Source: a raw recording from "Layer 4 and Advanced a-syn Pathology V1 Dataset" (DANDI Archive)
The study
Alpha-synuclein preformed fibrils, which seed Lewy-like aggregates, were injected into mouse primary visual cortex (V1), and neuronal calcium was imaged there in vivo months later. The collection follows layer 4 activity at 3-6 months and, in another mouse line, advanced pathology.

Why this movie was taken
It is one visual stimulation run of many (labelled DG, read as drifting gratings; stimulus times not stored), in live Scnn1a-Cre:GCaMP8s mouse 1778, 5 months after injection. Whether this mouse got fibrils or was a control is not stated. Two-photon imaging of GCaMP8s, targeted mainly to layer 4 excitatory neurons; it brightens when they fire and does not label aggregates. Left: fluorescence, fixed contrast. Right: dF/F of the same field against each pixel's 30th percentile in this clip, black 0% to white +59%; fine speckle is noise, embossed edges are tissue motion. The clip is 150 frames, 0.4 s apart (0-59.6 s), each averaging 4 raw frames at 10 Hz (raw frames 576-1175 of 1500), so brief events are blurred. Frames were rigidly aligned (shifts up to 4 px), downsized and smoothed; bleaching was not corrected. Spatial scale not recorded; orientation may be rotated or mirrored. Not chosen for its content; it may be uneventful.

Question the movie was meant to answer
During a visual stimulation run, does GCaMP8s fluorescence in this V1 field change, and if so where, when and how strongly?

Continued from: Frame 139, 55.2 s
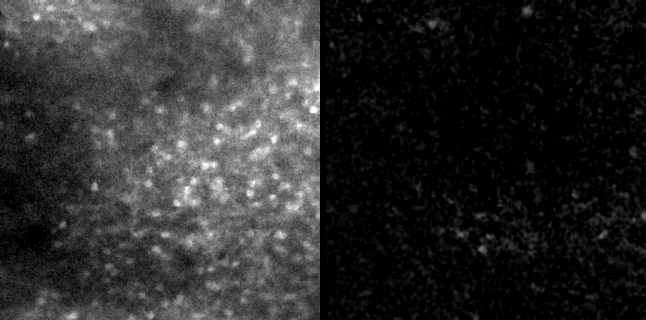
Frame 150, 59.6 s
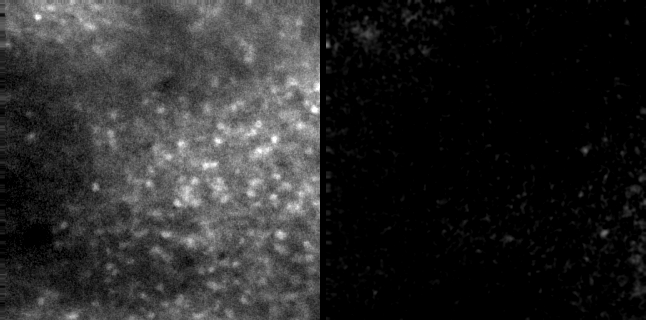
Layer 4 ends the clip much as it behaved throughout: a shared brightening, another near-silent period and only isolated firing. By 56.0 s the two upper-tissue neurons have mostly cleared their calcium and few somata stand above baseline. A diffuse GCaMP8s rise starts by 56.8 s, peaks at 57.2 s in dense and upper tissue, about 4 s after the 53.2-53.6 s rise, then continues more weakly at 58.0-58.4 s, mainly in the lower field, and is gone by 59.6 s. The tissue holds its position from 56.8 to 58.8 s, which favours repeated neuropil drive over lateral motion, though slightly streaky texture at 58.8 s suggests some movement then.

The jagged margin at 59.6 s shows the largest displacement of this interval within a dim frame, so movement need not bring brightening.

A neuron in the lower dense tissue, clearest at 55.6 s and lost by 56.0 s, is raised again at 58.8 s and stays up now against the dark background, probably from renewed spiking. Another dense-region soma is faintly raised from 59.2 s. Without stimulus times, neither can be called a grating response.

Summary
Layer 4 excitatory neurons combine thalamic and recurrent input. Their spikes admit calcium, which GCaMP8s reports until pumps and buffers clear it. Over 59.6 s this population mostly fired as a shifting set of scattered neurons. A neighbouring pair fired strongly at 8.0-8.4 s, and different cells followed at 8.8-10.8 s and 13.2-15.2 s. Recruitment was broad at 18.0-18.4 s. At 29.2-30.4 s one dense-region neuron held a plateau beside a local flank-border group; lower-field and bottom-margin cells fired strongly at 45.2-46.0 s, and a further set at 50.0-50.4 s. Several cells were recruited more than once. Most signals faded within about a second, consistent with calcium clearance, although a few lasted longer.

Alongside this firing, the diffuse signal rose and fell with a dominant period of about 4.0 s (peaks near 10, 13-14, 18, 22, 26, 30, 34-35, 37, 41, 46, 50, 54 and 57 s), with near-silent lulls between. It did not follow sideways tissue shifts, which were mostly a pixel or less, and the rhythm remained in unshifted frames alone. Motion or softening accompanied a few peaks, such as 18.0, 30.0 and 46.0 s, so it may add there. The layout of cells looked unchanged at the end.

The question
The movie answers this largely. GCaMP8s fluorescence clearly changes in two ways. Compact somatic rises occur mainly in the dense and lower tissue, with some in sparse tissue and beside the dark flank; many pass the +59% display ceiling (8.0-8.4, 9.2-10.0, 18.0-18.4, 20.0, 29.2-30.4 and 45.2-46.0 s). The strongest unsaturated soma rose about 84% at 45.2 s. The diffuse signal swings about 11% on average over each 4 s cycle, up to about 20% above resting level, by a similar fraction in dense tissue and dark flank. Frames at 12.4, 28.4 and 52.0 s show quiet.

The same roughly 4 s period appears in four other gratings runs from this study, across three mice in all (weakest in one), and not in the one spontaneous run compared. That makes repeated visual drive the likeliest source, but stimulus times are not stored, so no single event can be called grating-evoked or tuned. Without treatment status nothing here bears on alpha-synuclein.

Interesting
1. The diffuse brightening keeps a 4 s beat and somatic onsets favour the same part of the cycle (75 of 127 in 40% of it). Gratings drive layer 2/3 neuropil strongly and more reliably than nearby somata [PMC5519560], and layer 4 may do likewise. I am confident of the rhythm, fairly confident that it is visual, and less sure how much is neuropil rather than out-of-focus cells or depth changes. Stimulus times, running and pupil records, and a calcium-independent red reference label would settle this.

2. Neighbouring neurons differ in timing: the dense-region soma held a plateau from 29.2 to 30.4 s, while an adjacent one stood out only at 30.4 s. Different tuning to successive gratings, or unrelated spontaneous firing, could explain this. I am fairly sure of the timing and unsure of the cause. Repeated trials aligned to orientation would test it.

3. Many bright somata showed little dF/F, and in some brightenings (37.2, 41.2 s) they rose less than the tissue between them. They may hold more indicator, have raised resting calcium, or simply not have been driven; stressed cells are one possibility. I am moderately sure of the pattern, but one clip cannot establish silence. Longer recordings with varied stimuli, calcium-independent excitation to gauge indicator level, and later phospho-synuclein staining matched to the same cells would help.

